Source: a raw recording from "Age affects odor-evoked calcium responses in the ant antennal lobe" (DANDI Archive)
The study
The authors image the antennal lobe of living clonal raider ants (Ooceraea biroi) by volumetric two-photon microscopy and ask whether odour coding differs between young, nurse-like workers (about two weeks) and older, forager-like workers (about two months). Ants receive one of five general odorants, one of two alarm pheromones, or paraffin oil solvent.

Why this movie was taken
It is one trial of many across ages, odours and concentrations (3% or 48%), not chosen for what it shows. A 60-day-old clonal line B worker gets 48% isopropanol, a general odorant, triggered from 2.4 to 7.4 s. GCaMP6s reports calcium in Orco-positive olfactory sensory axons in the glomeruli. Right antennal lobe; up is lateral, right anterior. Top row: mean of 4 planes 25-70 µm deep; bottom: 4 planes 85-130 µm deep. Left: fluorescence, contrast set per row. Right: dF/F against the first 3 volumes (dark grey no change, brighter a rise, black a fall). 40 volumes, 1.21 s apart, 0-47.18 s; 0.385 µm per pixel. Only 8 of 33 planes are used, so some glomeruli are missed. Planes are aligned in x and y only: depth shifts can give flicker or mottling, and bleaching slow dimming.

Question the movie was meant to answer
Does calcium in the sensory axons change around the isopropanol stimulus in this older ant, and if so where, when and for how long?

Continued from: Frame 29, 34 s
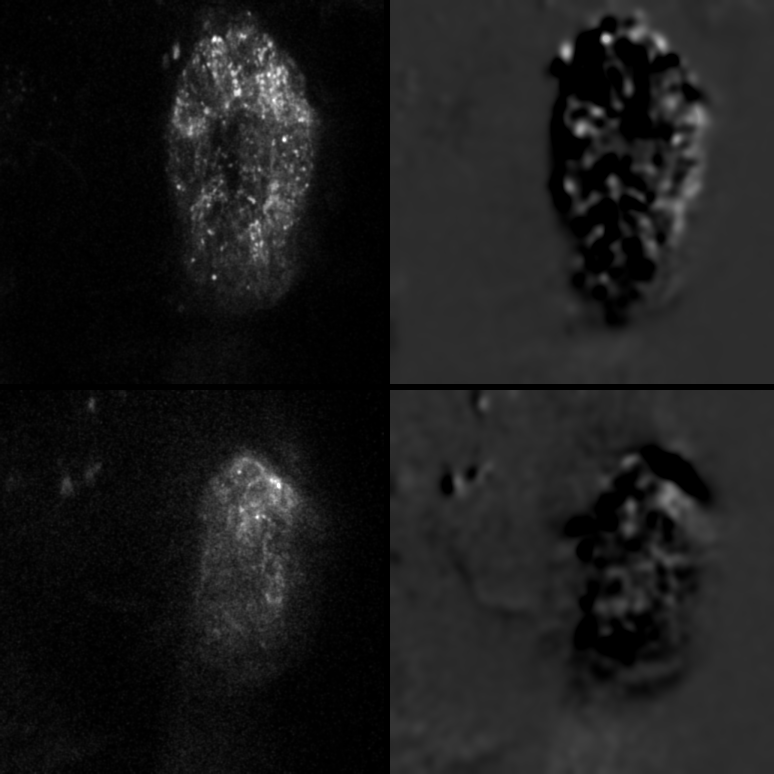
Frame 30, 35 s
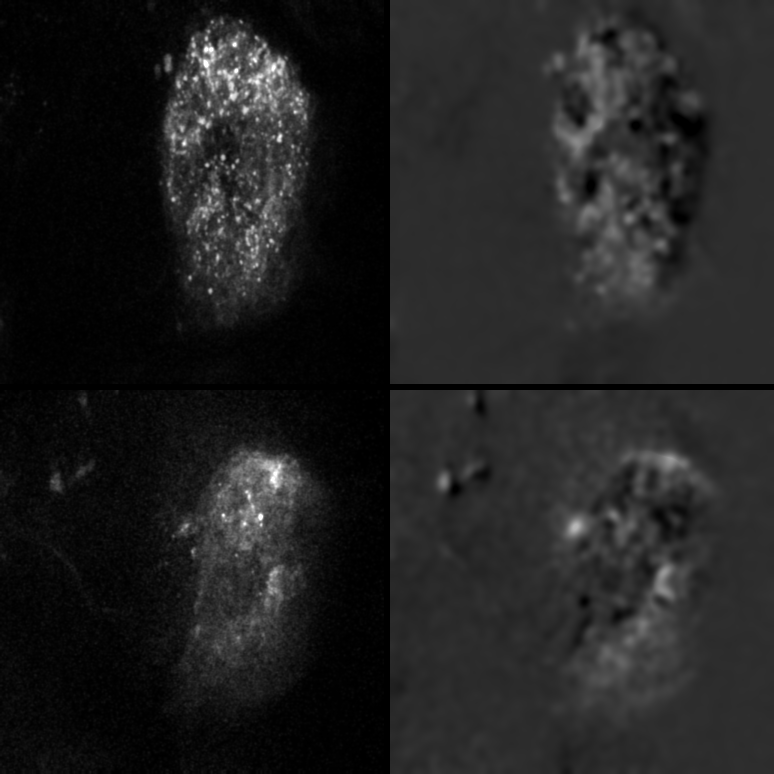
The antennal lobe returns within one volume, close to its 33 s position, so the regained signal is probably restored anatomy rather than renewed firing. Superficial axon puncta refill the lobe, its anterior edge flips back below baseline, and the deep lobe widens as its posterior-edge spot returns. The dark-cored posterolateral ring also reappears, though less complete. Because it follows lobe position, it is better explained as a displaced glomerular outline than as a recruited glomerulus.

The anterior Orco-positive terminals read high again about 28 s after the pulse, as a short crescent in both raw signal and dF/F. This supports displacement at 34 s, but slow calcium clearance and depth offset remain unseparated. The patch medial to the lateral rim disappears, leaving that anterolateral territory mottled near or below baseline beneath a thin bright rim. Repeating the 33 s pattern, this modestly strengthens the case for real calcium decline there. The diffuse medial rise in both depths is probably positional.

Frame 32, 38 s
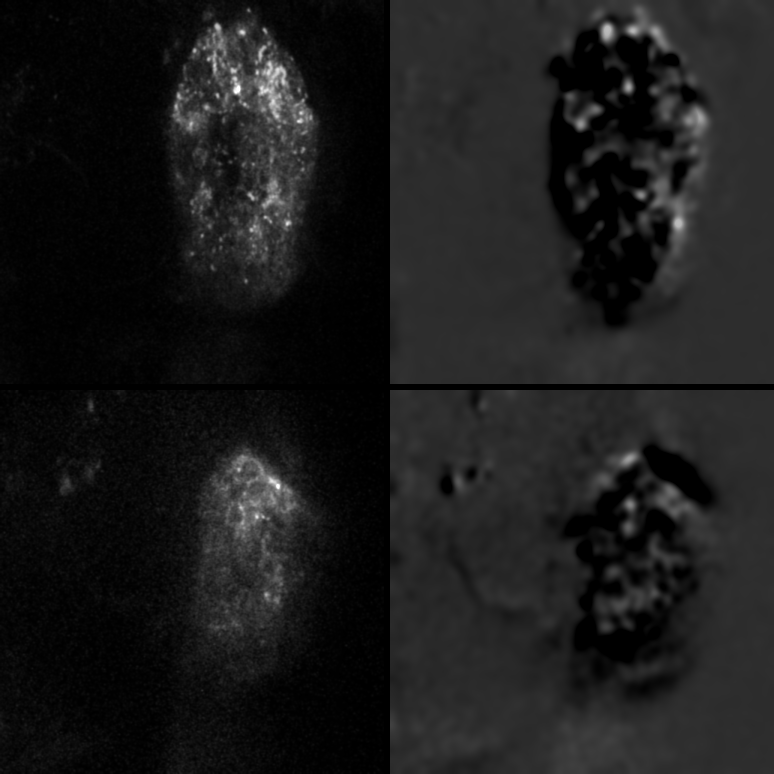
At 36 s the antennal lobe probably settles near its 0 s position, giving a rare fair test of the response. As at 0 s, the superficial axons read mostly above baseline and the deep lobe mostly at or below it. The deep lateral rim and diffuse medial rise disappear, supporting their positional origin. The anterior Orco-positive terminals still form a weak, glomerulus-sized rise about 29 s after the pulse, so some calcium may remain, but the stronger crescent at 35 s was probably inflated by depth. The anterolateral territory is near or below baseline, again favouring decline there.

By 38 s the lobe makes a fifth abrupt movement. Superficial puncta vanish, the anterior edge brightens and the deep lobe narrows as its posterior-edge spot disappears. A thin posterior branch also darkens, so displacement explains this better than inhibition. The anterior terminals' loss is therefore not recovery, and the weak band medial to the blackened lateral rim is probably positional.

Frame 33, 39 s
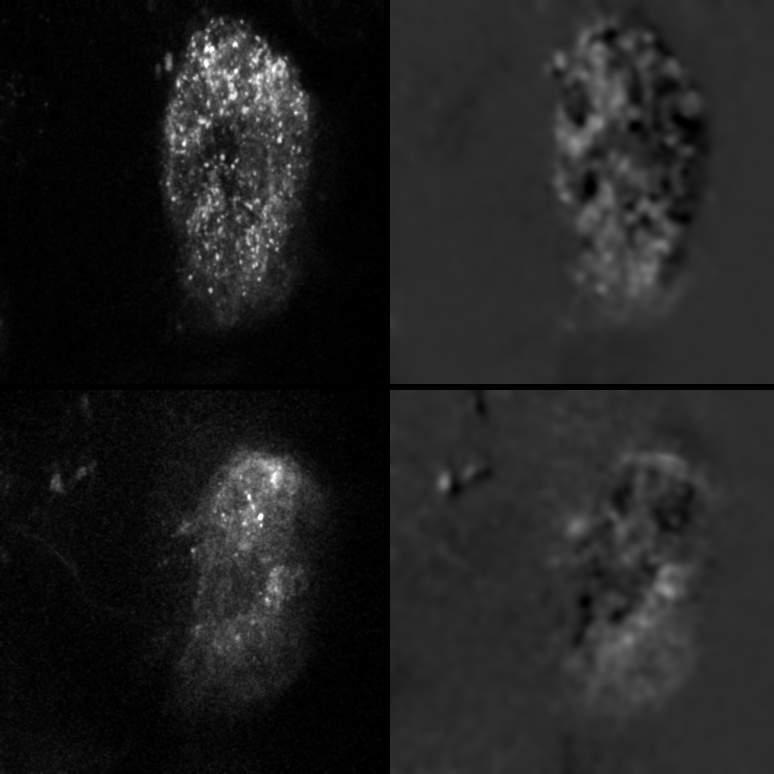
The antennal lobe moves back within one volume, so the widespread regain of signal is probably restored anatomy rather than Orco-positive terminals firing again. Axon puncta refill the superficial lobe to its medial end, while its anterior edge flips from above to below baseline. The deep lobe widens and its posterior-edge spot returns, as after the excursions at 18, 30 and 34 s.

In the deep lobe, the anterior Orco-positive terminals again read high, about 31 s after the pulse, now as a compact patch rather than a clear ring. Some calcium may remain, but this patch runs into a diffuse medial rise that was absent at 36 s, when the lobe sat near its starting depth. Depth offset therefore probably inflates it, and 36 s remains the fairer estimate of what is left. The anterolateral territory lies at or below baseline beneath a thin bright rim, as at 33 and 35 s, consistent with its calcium having declined.

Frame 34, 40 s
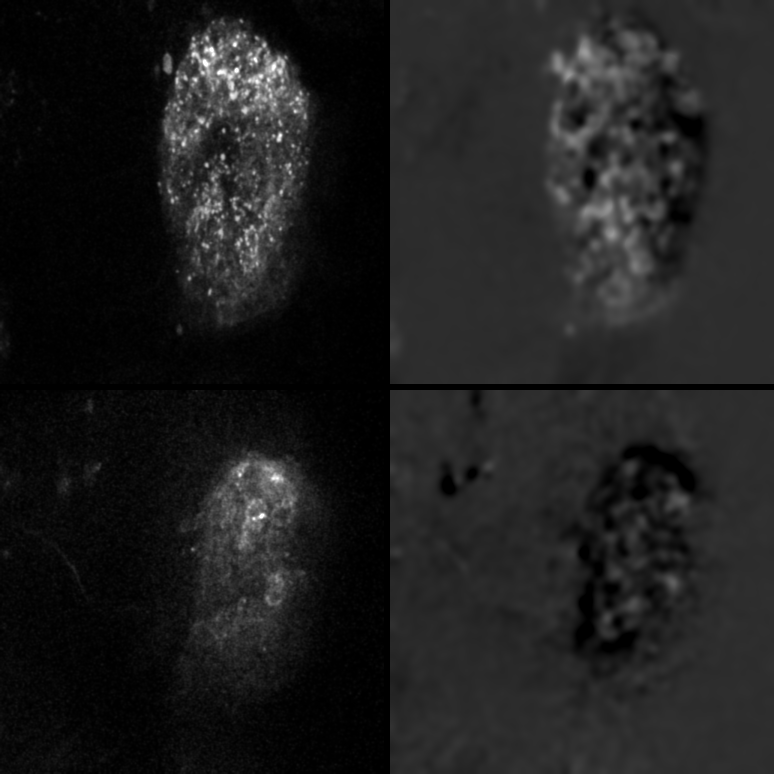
The antennal lobe shifts again, so the sudden deep-lobe dimming is probably positional rather than inhibition of Orco-positive terminals. Unlike in the five excursions, the superficial axons stay dense and read mostly above baseline. The deep lobe falls at its lateral, posterior and medial margins, and branches posterior to it darken too. Selective inhibition of glomeruli would not dim structures outside the lobe. The pattern resembles 0 and 36 s, suggesting a position near the starting depth, though the strongly dark deep margins make the match uncertain.

The anterior terminals keep only a small, weak rise about 33 s after the pulse, and the diffuse medial rise vanishes. This supports depth having inflated the 39 s patch and leaves little residual calcium, if any. A crisp ring nevertheless shows there in raw signal, fitting rind-restricted axon endings; the outline alone does not prove raised calcium. The faint patch medial to the blackened lateral rim is probably positional, as before.

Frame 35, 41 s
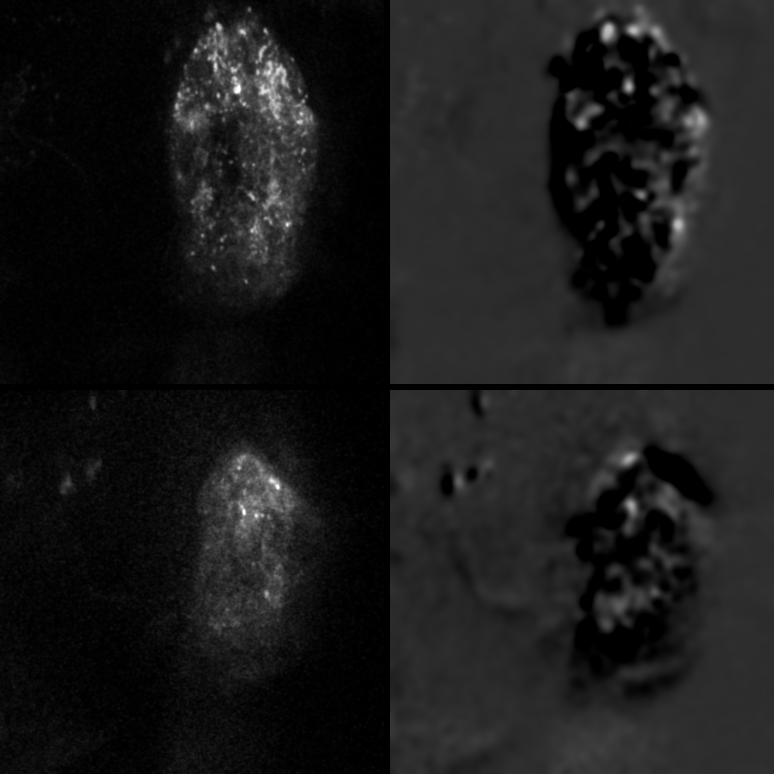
The antennal lobe makes its sixth abrupt movement, so the broad loss of signal is probably displacement rather than silencing of Orco-positive terminals. Within one volume, superficial puncta thin out, the posterior and medial margins fall far below baseline and the anterior edge flips above it, while the deep lobe narrows and its posterior-edge spot disappears. A thin branch posterior to the lobe fades from the deep planes as a faint line appears at a similar site in the superficial ones. If it is the same branch, this supports the 1 s guess that the brain shifts toward the objective.

The anterior terminals lose their crisp ring, leaving a few spots, which cannot be read as calcium recovery. A compact patch fills the dark-cored superficial posterolateral site, as at 38 s, and a rounded outline already lay there during the movement at 1 s, before the odour. It is therefore probably a deeper glomerulus moved into view rather than a late response. Since 30 s these excursions have come at every third volume, about 3.6 s apart. Such regularity suggests a rhythm, perhaps from gut or muscle, though sampling every 1.2 s could disguise a faster one, and isopropanol need not be the cause.

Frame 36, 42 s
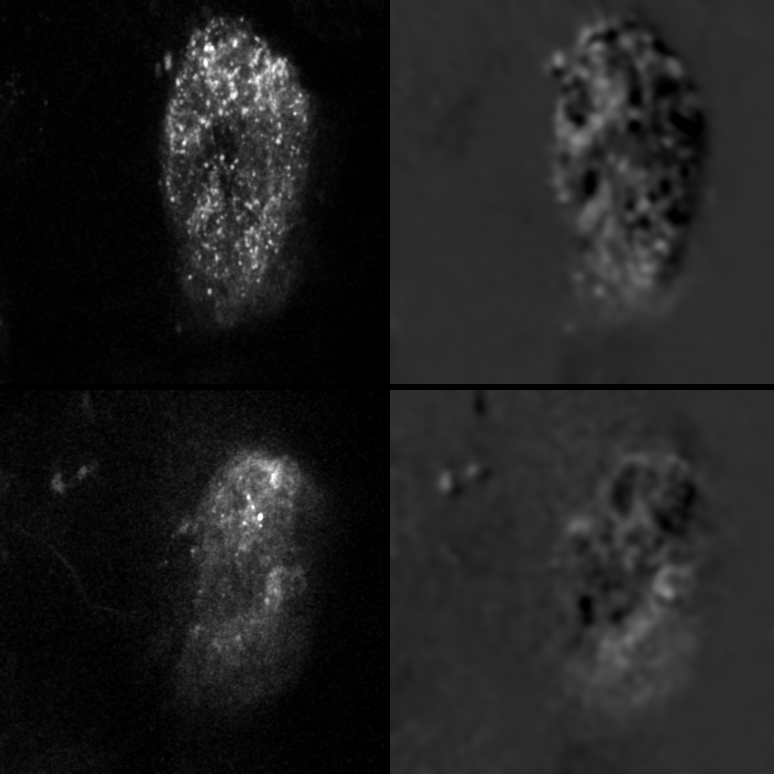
The antennal lobe returns within one volume from its sixth excursion, so the regained signal is probably restored anatomy rather than Orco-positive terminals firing again. Axon puncta refill the superficial lobe to its medial end and its anterior edge flips below baseline, while the deep lobe widens. The thin branch posterior to the lobe leaves the superficial planes and reappears in the deep ones. This swap strengthens the case that it is one branch and that the brain moves in depth.

In the deep lobe, the anterior terminals again form a glomerulus-sized ring with a dim core, about 35 s after the pulse. The diffuse medial rise returns with it, as at 39 s, so depth probably inflates the ring, and 36 and 40 s remain fairer estimates of the little calcium left. The anterolateral territory stays mottled at or below baseline, now under only a faint rim, consistent with its decline. The compact superficial posterolateral patch breaks back into a dark-cored outline, supporting its positional origin.

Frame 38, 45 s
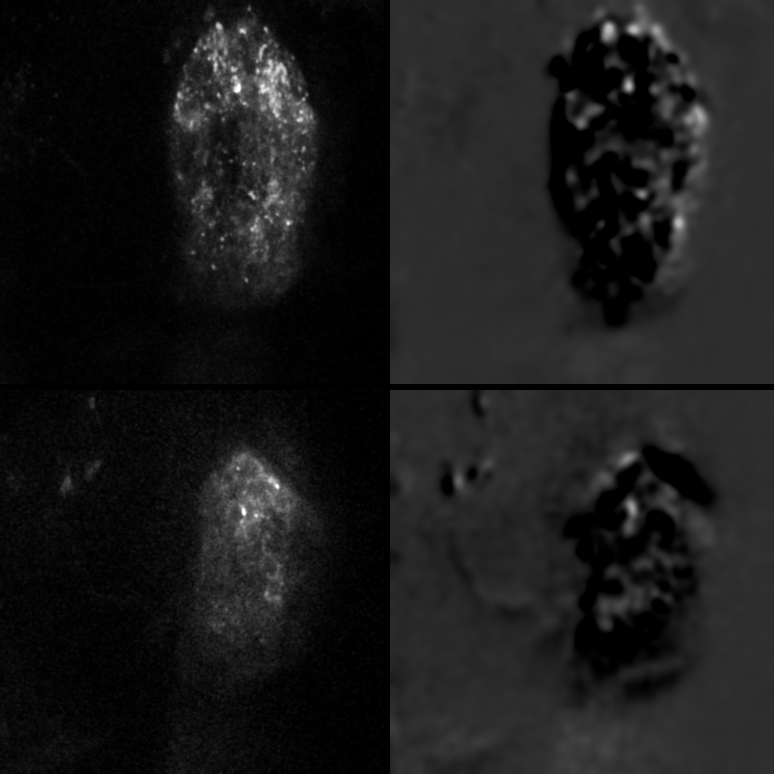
The antennal lobe makes its seventh abrupt movement at 45 s, so the broad signal loss is probably displacement rather than silencing of Orco-positive terminals. A smaller drift comes first. At 44 s the superficial axons read further above baseline, while the spots posterior to the deep lobe flip below it, as if the lobe were edging toward its starting depth. The anterior terminals' ring weakens with this drift but stays visible about 36 s after the pulse, which again suggests that depth inflates it, though some residual calcium cannot be excluded.

Then, within one volume, superficial puncta vanish, the anterior edge brightens and the deep lobe narrows. The thin posterior branch darkens in the deep planes, and the anterior ring gives way to a few spots, so its loss is not calcium recovery. A compact patch again fills the dark-cored superficial posterolateral site, as at 41 s, strengthening the reading of a deeper glomerulus moved into view rather than a late response.

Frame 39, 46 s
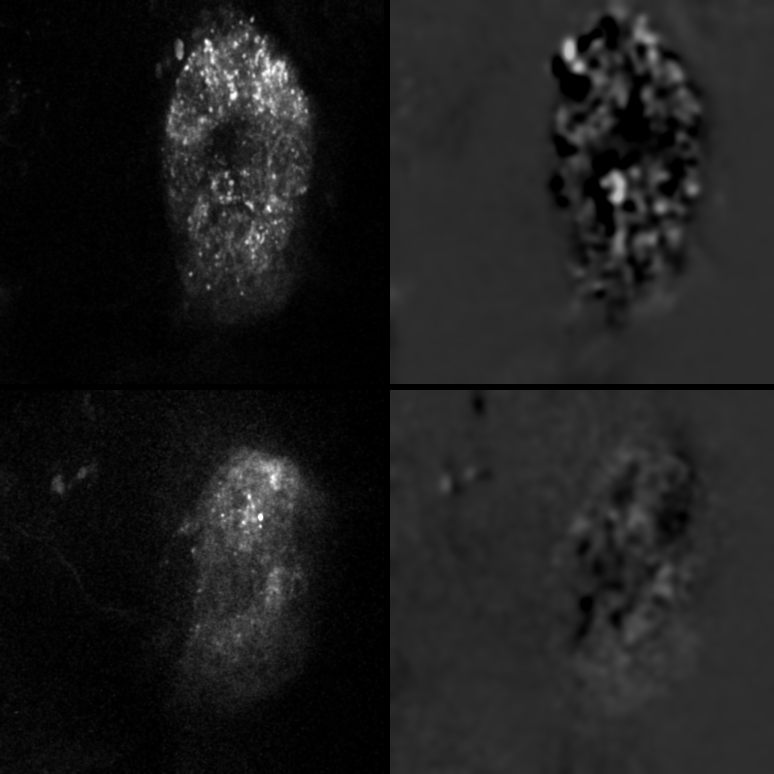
The deep lobe returns within one volume from its seventh excursion, so the regained signal is probably restored anatomy rather than Orco-positive terminals firing again. Its outline widens and its neuropil reads near baseline almost throughout, while the thin posterior branch shows clearly in raw signal with little dF/F change, so the deep planes probably lie close to their baseline depth. This offers another fair test. About 39 s after the pulse, the anterior terminals keep only a weak rise, barely above the mottling, and the anterolateral territory is slightly below baseline. Most stimulus-linked calcium has therefore probably cleared from both.

The superficial lobe has returned only partly, as at 31 s: axon puncta refill it incompletely, and the compact posterolateral patch breaks into mottling, supporting its positional origin. In the central superficial lobe, a small ring of puncta appears with a bright crescent in dF/F. A similar ring showed nearby during the 18 s excursion, so it is probably a glomerular rind that comes into view at an intermediate depth rather than a late response.

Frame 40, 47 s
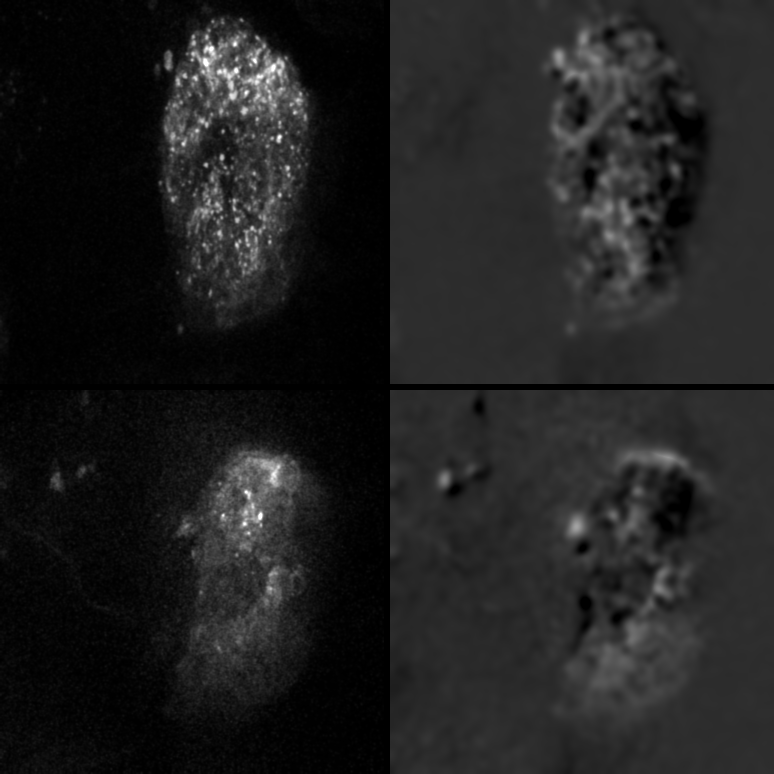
The superficial lobe now completes its return from the seventh excursion, so the regained signal is probably restored anatomy rather than Orco-positive terminals firing again. Axon puncta refill it medially, its anterior edge falls below baseline and the dark-cored posterolateral outline reappears. The small central ring vanishes after one volume, which favours a displaced rind over a late response.

In the deep lobe, the anterior terminals strengthen to a broken ring about 40 s after the pulse, but the lateral rim and diffuse medial rise return with it, as at 33-35 s, so depth probably inflates it. The anterolateral territory stays below baseline.

Overall, isopropanol probably recruited an anterolateral and an anterior deep territory, plus a superficial posterior one, from about 5-6 s. The superficial site had recovered by 19 s. Anterolateral calcium declined steadily from about 10 s and was near rest by 29 s. Anterior calcium was weak by 36 s, though movement leaves its exact duration unresolved.

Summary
In the ant's antennal lobe, Orco-positive sensory axons sort into glomeruli, where odour-driven spikes admit calcium and GCaMP6s brightens. This is the lobe's input; its output is not measured. After the 2.4 s trigger, three territories rose faintly by about 5 s and clearly by 6 s: a deep anterolateral patch, a deep anterior ring with a dim core, and a superficial patch on the posterior margin. Smaller deep patches medial to the ring rose and faded sooner. All outlasted the pulse's end at 7.4 s. The superficial patch peaked near 8 s, about 40% above its 0 s level, and was back at its pre-response level by 19 s. The anterolateral patch peaked near 8-10 s and declined steadily, its medial part reaching baseline by 29 s. The ring seemed to last longer, but was weak at 36 and 40 s. Lingering odour, firing, or slow calcium clearance or reporter decay could explain the persistence.

The lobe also moved abruptly at 1, 18, 30, 34, 38, 41 and 45 s. Superficial puncta vanished each time, and from 18 s on the deep lobe narrowed too; both largely recovered within one or two volumes. Brain displacement explains this better than synchronous inhibition. The first movement preceded the odour and entered the baseline.

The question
Largely answered. Isopropanol probably raised calcium at two deep sites and one superficial site, beginning 2-4 s after the trigger and outlasting the pulse; the 6-12 s frames show this best. All three sites rose again in a repeat isopropanol trial in the same ant. With ethylpyrazine in this ant, the superficial site did not rise and the ring rose little, but the anterolateral site rose strongly, so that region is not selective for isopropanol. Anterolateral decline is real: it is smooth between movements, and the patch exposed at 18 s shrank at 30 and 34 s. The ring's duration stays uncertain, because depth probably inflates its later crescents. Unsampled glomeruli may have responded, and without solvent or young ants these trials cannot exclude a mechanical response or show an effect of age.

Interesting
1. The superficial posterior site recovers by 19 s, when the anterolateral site is still raised. Receptor unbinding, adaptation or calcium clearance could differ between their neurons. Confidence is moderate for this pair and low for the ring, which depth confounds. Repeated trials with three-dimensional registration and a calcium-insensitive reference label, plus antennal recordings, would test this.

2. The anterior territory is a ring with a dim core, already visible in raw signal at 0 s. Sensory terminals may occupy mainly the glomerular rind, as in most honeybee glomeruli (PMC3807565), leaving the core to other neurites. Confidence is moderate for the anatomy, but the outline alone does not show activity. Co-labelling sensory axons and projection neurons in fixed brains would test it.

3. The lobe's excursions become rhythmic late: after intervals of 17 and 12 s, they recur every third volume, about 3.6 s apart. Similar jumps occur in the same ant's other isopropanol trial and in its ethylpyrazine trial, so isopropanol is not required. Gut or muscle rhythms could drive them, and slow sampling may disguise a faster beat. Confidence is high for movement, low for its cause. Filming the body with faster imaging would test this.

